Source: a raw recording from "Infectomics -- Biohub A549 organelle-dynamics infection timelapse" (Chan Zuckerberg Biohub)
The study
The archive films live A549 human lung adenocarcinoma cells carrying fluorescent reporters, in 3D over time, on Mantis, a combined label-free and light-sheet microscope, with and without flavivirus. With this marker there are 45 dengue fields (five wells) and 9 uninfected fields (one well).

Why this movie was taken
It is one of that collection, not chosen for what it shows, and may be uneventful. Dengue virus was added at MOI 5. Left panel, light-sheet fluorescence: green is SEC61B (endoplasmic reticulum), magenta is pAL40, a viral infection reporter. From general knowledge, not the record, sensors of this kind are anchored in the endoplasmic reticulum and move into the nucleus once the viral protease cuts them. Right panel: label-free phase of the same field, one plane. 67 frames, 30 min apart, from 3 to 36 h after infection (taking the archive's time as that of the first frame); 0.227 µm per pixel. Fluorescence is a projection that may not span the whole cell depth, shown with gamma 0.7; the brightest parts can saturate. Bleaching, drift and focus are uncorrected. Fields of one well may overlap.

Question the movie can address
Do the reporter's location and brightness, the endoplasmic reticulum and the cells' shape or number change over time, and if so when and in which cells?

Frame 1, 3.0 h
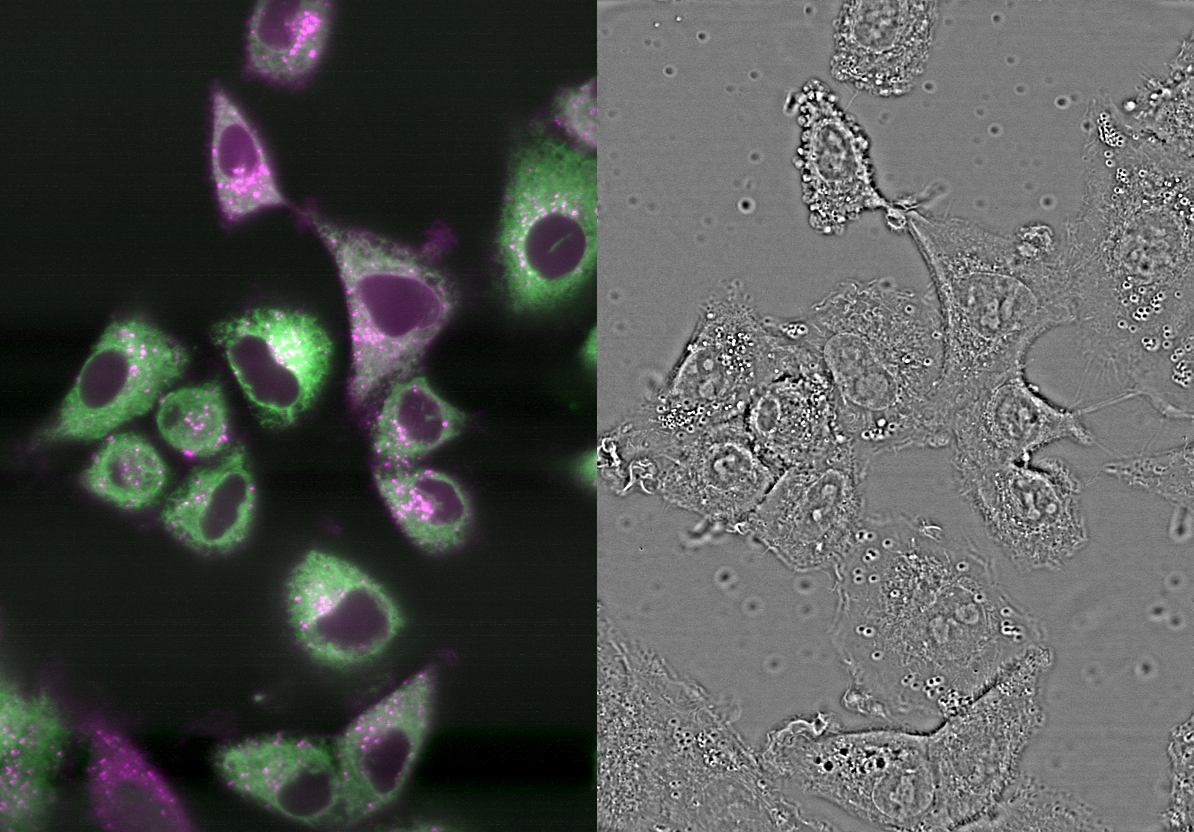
These A549 lung epithelial cells make secretory and membrane proteins at the endoplasmic reticulum (ER), where SEC61B is part of the translocon, the channel for nascent chains. Dengue uses the same machinery: after endocytic entry its RNA genome is translated at the ER into one polyprotein, cut by host proteases and the viral NS2B-NS3 protease, and replication then remodels ER membrane. If pAL40 is the usual ER-anchored sensor, viral cleavage should release it into the nucleus, so the movie can test when, and in which cells, this happens.

At 3 h the ER looks intact: SEC61B forms a fine peripheral meshwork, denser beside the nucleus, and continues into the nuclear envelope. A thin SEC61B line inside one large nucleus is probably an envelope infolding. pAL40 varies widely between cells; it overlaps the ER network in some, while bright puncta, perhaps lysosomes or aggregates, cluster near many nuclei. Nuclei carry only a dim, even pAL40 haze, no brighter than the surrounding cytoplasm in most cells, so there is no clear sign of cleavage; the haze may be baseline leakage or out-of-focus light. Most cells are spread and attached, with visible nucleoli and refractile vesicles or droplets, though one narrow cell is already retracted with a beaded margin. Infection cannot yet be assigned to any cell.

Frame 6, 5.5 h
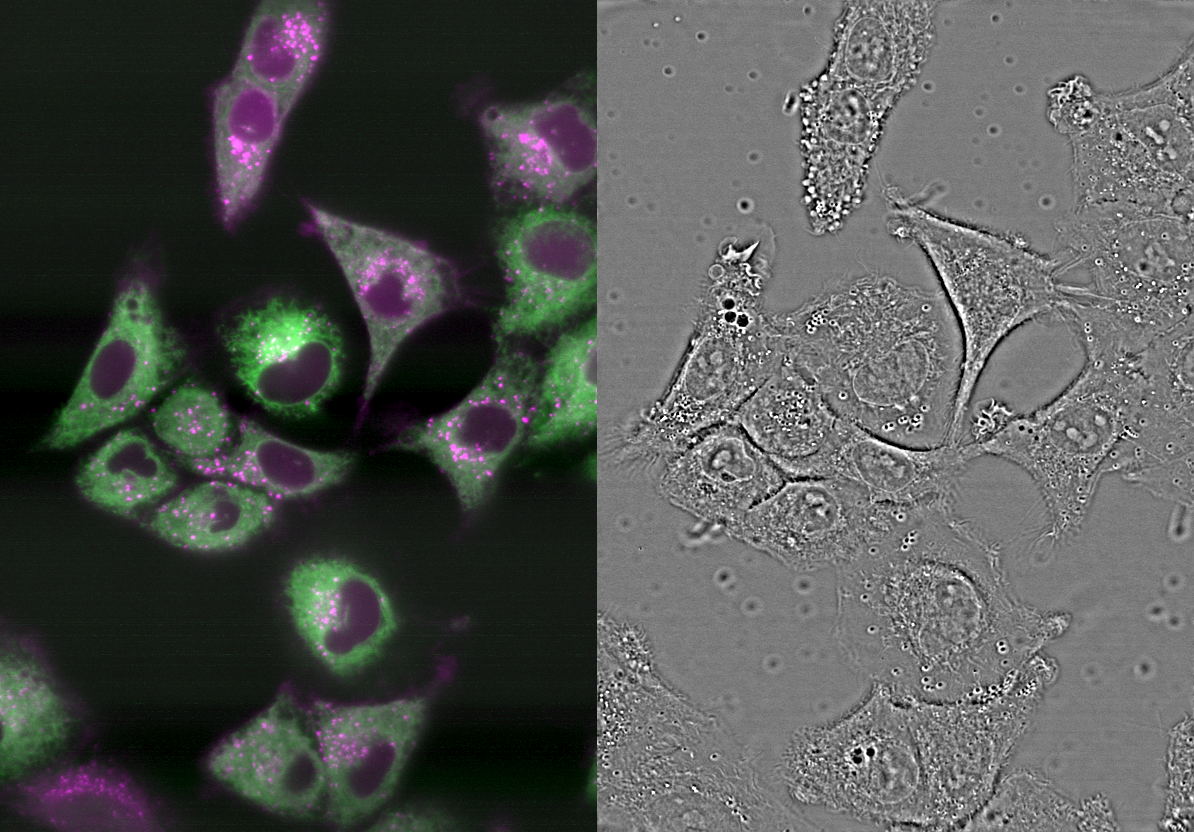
The cells spend this interval migrating, dividing and remodelling their adhesions, with no convincing sign of viral protease activity. The large upper-right cell whose nucleus held the SEC61B line draws in onto retraction fibres at 3.5 h, keeps SEC61B out of an irregular central region, probably chromosomes and spindle, and is two daughters by 4.0 h; the infolding may therefore have been an early mitotic change. The two small neighbouring cells part between 4.0 and 4.5 h; one crawls into the nearby cluster while the other spreads as a polygonal cell. The narrow cell joins the cell above it, and its stretched link to the triangular cell is lost by 4.5 h, probably as actomyosin contraction overcame a weak attachment. Its margin smooths at 4.0 h and beads again, so the beading is reversible, probably blebbing rather than dying.

SEC61B still forms a continuous meshwork and nuclear rim. The cell with the densest ER keeps it packed into its nuclear indentation, perhaps around the centrosome and Golgi. pAL40 puncta regroup around nuclei, consistent with vesicle transport, but nuclear pAL40 stays about equal to the cytoplasm. Viral protein may still be too scarce for detectable cleavage, or these cells may be uninfected.

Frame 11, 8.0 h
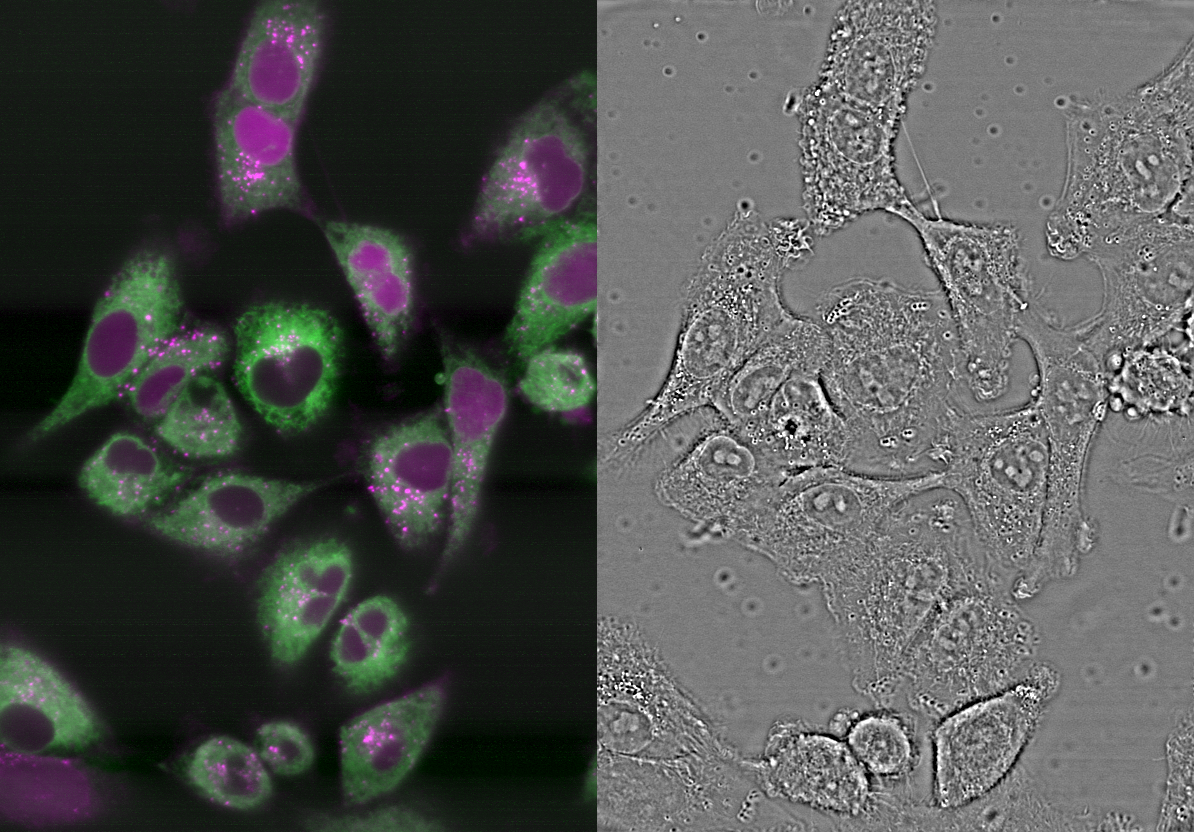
Viral protease activity is probably appearing: in the narrow cell nuclear pAL40 climbs in nearly every frame from 6.0 h, from about equal to the surrounding cytoplasm at 5.5 h to nearly twice it by 8.0 h, while the cytoplasmic haze halves and SEC61B remains reticular. This cell does not divide here, so mitotic mixing cannot explain the shift. Cleavage and nuclear import of the ER-anchored sensor fit. Uninfected fields of this age keep nuclei dimmer than cytoplasm, which argues against baseline leakage, and in another cell line a similar dengue sensor entered nuclei from about 8 h (PMC9640912).

The triangular cell divides by 6.0 h. Its daughters respread, briefly linked by a thin strand, and their nuclei also gain pAL40. Nuclear envelope breakdown could have contributed, but the signal keeps rising after the nuclei reform. The isolated cell below the cluster rounds at 7.0 h on retraction fibres and yields two daughters by 7.5 h, with lobed nuclei that stay dim, so division alone does not load the reporter. A cell below them rounds at 7.5 h and becomes two by 8.0 h. Dividing cells therefore show no general arrest. The dense-ER cell's nucleus also stays dim, although its indentation deepens.

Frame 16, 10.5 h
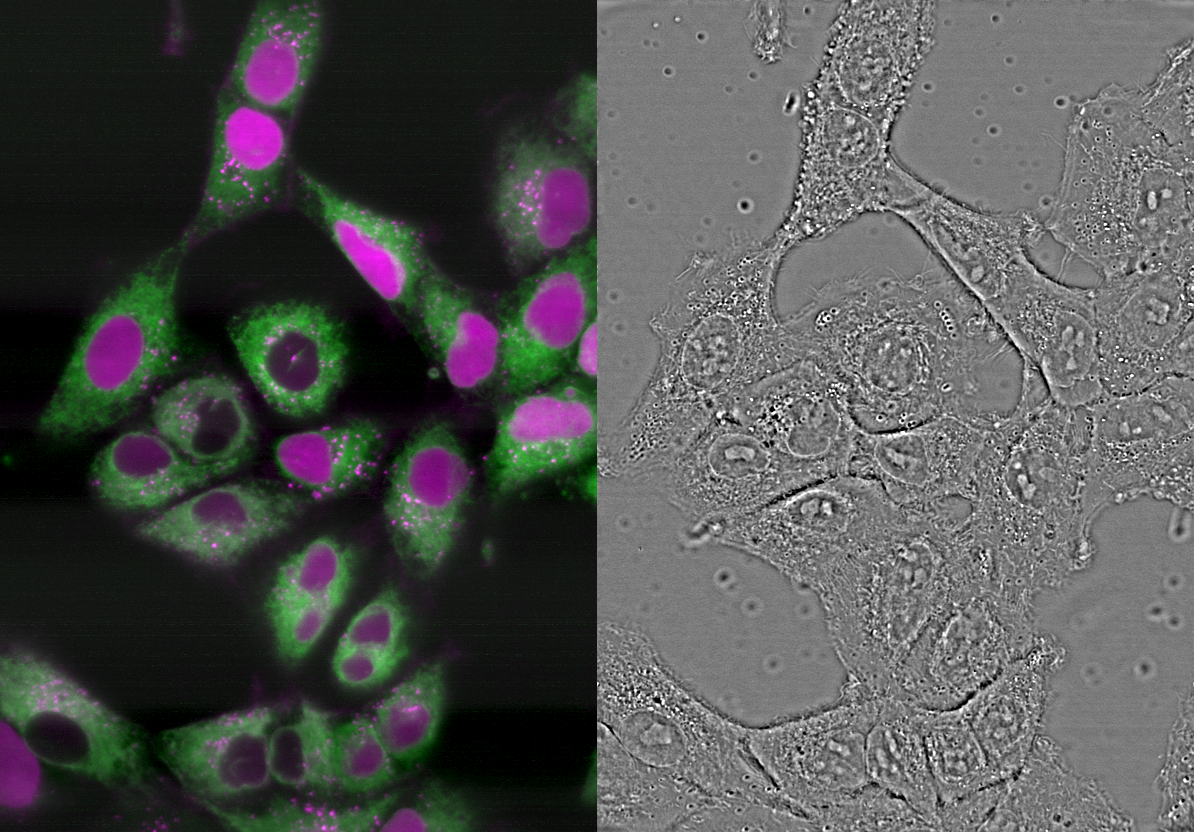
Viral protease activity now looks likely in many cells, and it starts at different times in each. pAL40 climbs steadily in the nuclei of the lower cell of the upper pair and the elongated cell below it, then in the undivided cell left of the cluster and the small puncta-rich cell, which meanwhile crawls between its neighbours. As nuclei fill, the diffuse cytoplasmic pAL40 fades, leaving SEC61B reticular. That reciprocal shift favours cleavage and import over increased expression alone, and uninfected fields of this age show no such filling. The puncta persist, perhaps as a pool the protease cannot reach.

The dense-ER cell and the lower-left cell keep dim nuclei, so the rise is not a field-wide brightness change; they may be uninfected, slower, or poor in reporter.

Division continues: a lower cell rounds at 8.5 h and yields two daughters by 9.0 h. Their nuclei gain moderate pAL40, while the neighbouring earlier pair stays dim. The lobed-nucleus daughters, dim before, now begin to fill. The dense-ER cell's nuclear indentation relaxes by 9.5–10 h, so it was reversible. Cells remain spread, with no visible cytopathic effect.

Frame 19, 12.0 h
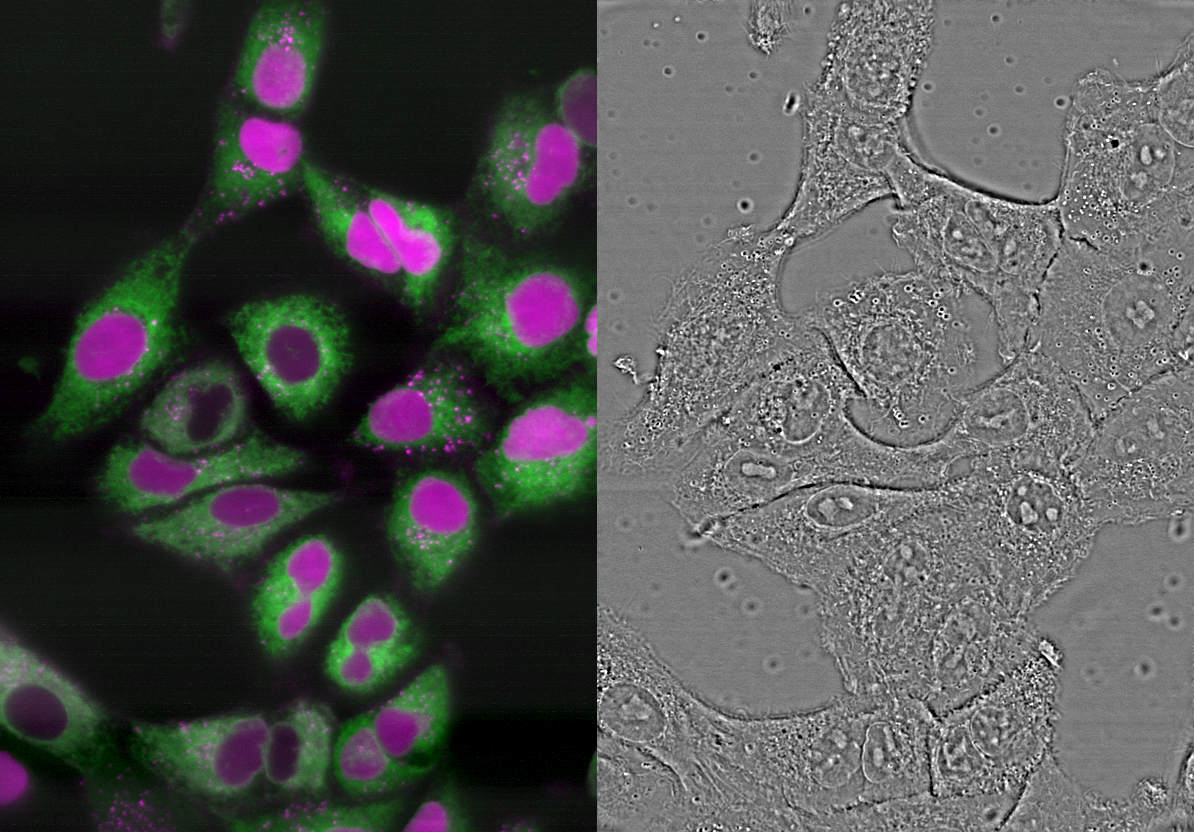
Viral protease activity probably continues to spread through the culture. pAL40 rises in the nuclei of the two flattened cells at the left of the cluster, in both lobed-nucleus daughters and in the lower pair of daughters. The central dense-ER cell, dim until now, shows a slight nuclear rise from about 11.5 h, so it may be a late responder rather than uninfected. The lower-left cell and the cell with the folded nucleus stay much dimmer. SEC61B remains reticular everywhere, so reporter release still precedes any visible ER reorganization.

The largest change is mechanical. The stretched elongated cell and its lower neighbour release their lower anchorage between 10.5 and 11.5 h and recoil together, blebbing briefly before respreading by 12.0 h. Two separate nuclei are present throughout and now press side by side, so this is not division; fusion is possible but unproven. Stored actomyosin tension would explain the fast recoil. Meanwhile the puncta-rich cell crawls rightward with its pAL40-filled nucleus, so reporter activation has not stopped motility.

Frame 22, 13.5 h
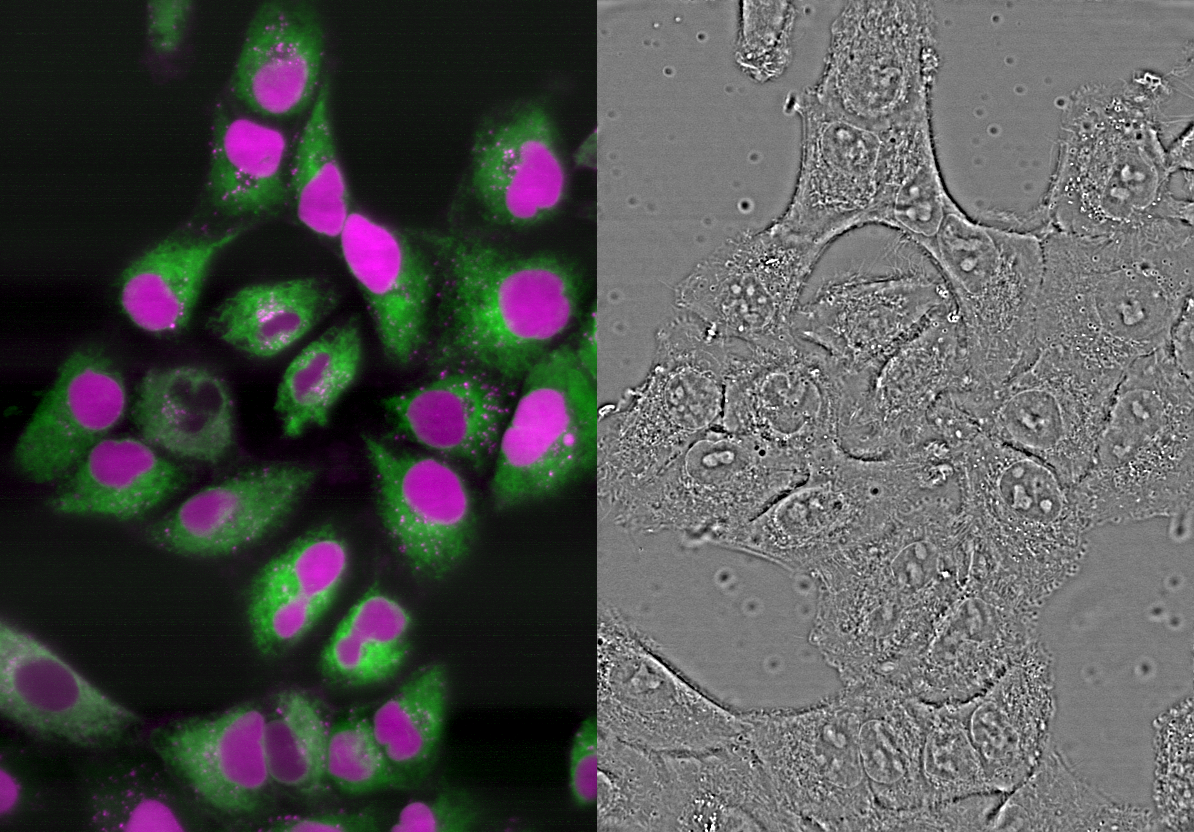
Cells with probable viral protease activity can still complete mitosis, and the division here is a useful test of the reporter. The undivided cell left of the cluster, its nucleus already full of pAL40, rounds on retraction fibres at 12.5 h; its concentrated nuclear signal is lost and diffuse pAL40 spreads through the cell, as expected once the nuclear envelope opens. By 13.0 h its two daughters have bright nuclei again. Such rapid reloading suggests a soluble, import-competent pool, as a cleaved sensor should be.

The central dense-ER cell follows, rounding at 13.0 h with SEC61B excluded from its chromosome and spindle region, then forming two daughters by 13.5 h. At a similar stage their nuclei are much dimmer, so division does not itself fill nuclei; this cell probably had less cleaved reporter.

The recoiled pair now separates into two cells, each with one nucleus, making the fusion I considered unlikely. The lower-left nucleus brightens slightly, while the folded nucleus stays dim. Interphase SEC61B is still reticular but starts to thicken on one side of some nuclei, which uninfected fields of this age show much less; early virus-driven ER clustering is possible.

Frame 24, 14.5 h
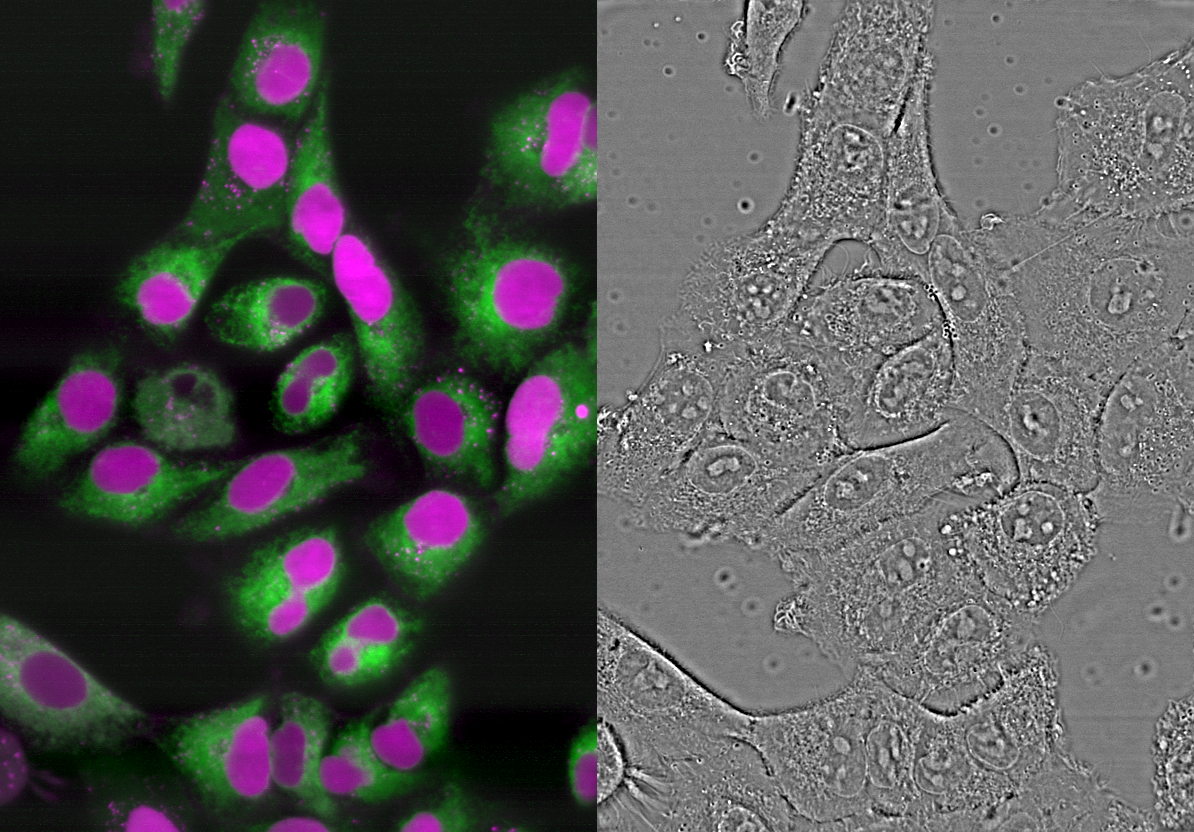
The daughters of the central dense-ER cell rebuild interphase architecture while keeping only moderate nuclear pAL40. Their compact, irregular nuclei enlarge and fill evenly, the perinuclear pAL40 seen just after division diminishes, and SEC61B opens back into a meshwork. Reimport of a small cleaved pool would fit, with any ongoing cleavage adding slowly. The lower daughter's nucleus stays constricted, perhaps from uneven envelope reassembly or crowding.

Mitotic entry continues: at the lower-left edge, a cell with a bright nucleus at 14.0 h is round on retraction fibres by 14.5 h, and its pAL40 is now dim and diffuse. This repeats the dispersal expected on envelope breakdown, though the cell is only partly in view.

Adhesion also keeps remodelling. The upper-right cell pulls away from the cluster, stretching its contact to a thin strand, while the flattened cell below the folded-nucleus cell elongates and advances a broad lamella into the gap. The folded nucleus still gains no pAL40. Around many interphase nuclei SEC61B now lies denser on one side, a skew that uninfected fields of this age largely lack, so dengue-driven ER clustering is probably under way.

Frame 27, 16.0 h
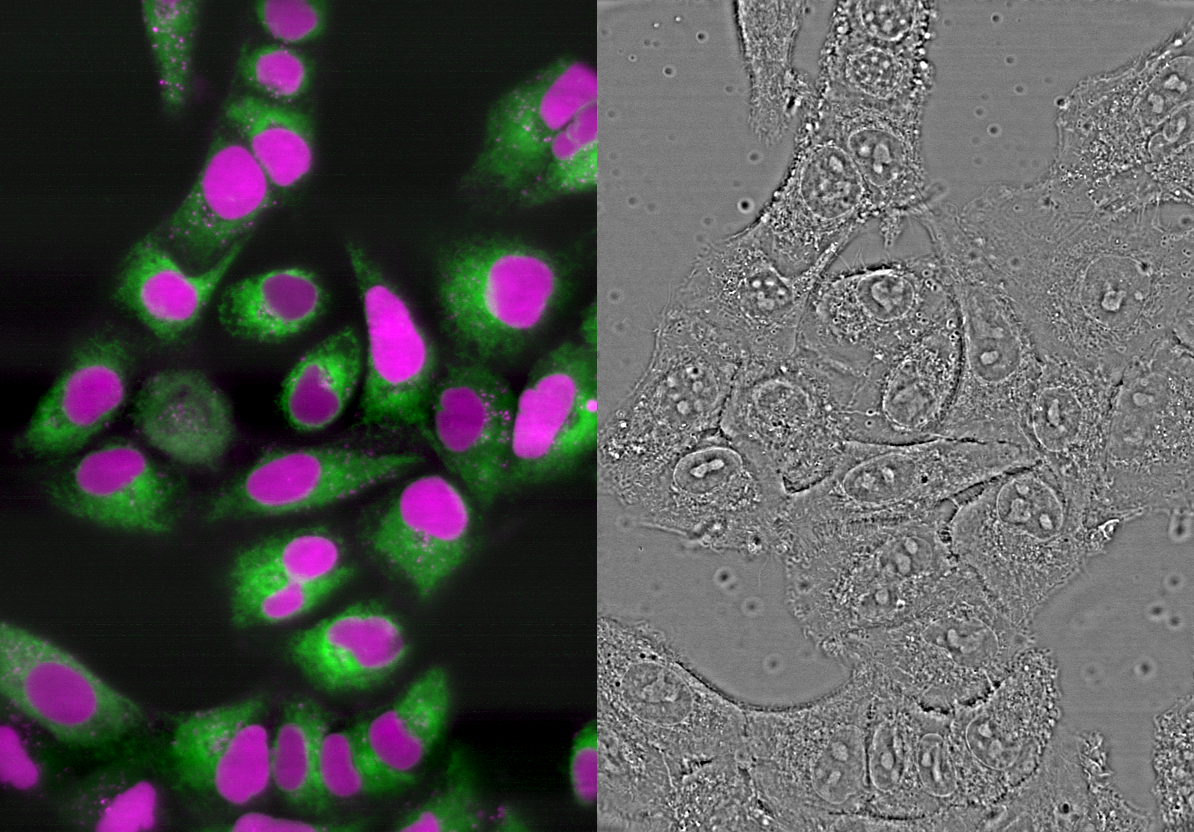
Cells with strong nuclear pAL40 keep entering and completing mitosis, so probable protease activity still imposes no general cell-cycle block. The uppermost cell of the cluster rounds at 15.0 h, its concentrated nuclear signal replaced by diffuse pAL40, blebs vigorously at 15.5 h, and is two daughters with bright nuclei by 16.0 h. This blebbing is probably contractile cortex during division rather than death, because both daughters reattach. Fast reloading again suggests a soluble cleaved pool. The lower-left cell joins the responders without dividing: its nuclear pAL40 rises steadily, by about 70% between 14.5 and 16.0 h.

Crawling pulls the touching elongated cells apart: the upper joins its neighbour, while the lower withdraws downward, trailing a thin tail and a tapered nucleus, probably shaped by tension. The cell below the folded-nucleus cell loses its broad lamella by 15.5 h and becomes spindle-shaped.

The folded nucleus disappears from the fluorescence by 16.0 h although phase still outlines it, so it has probably left the imaged depth and its reporter cannot be judged. Its cytoplasm still holds pAL40 with SEC61B, consistent with little cleavage so far. In many other cells SEC61B stays concentrated on one side of the nucleus.

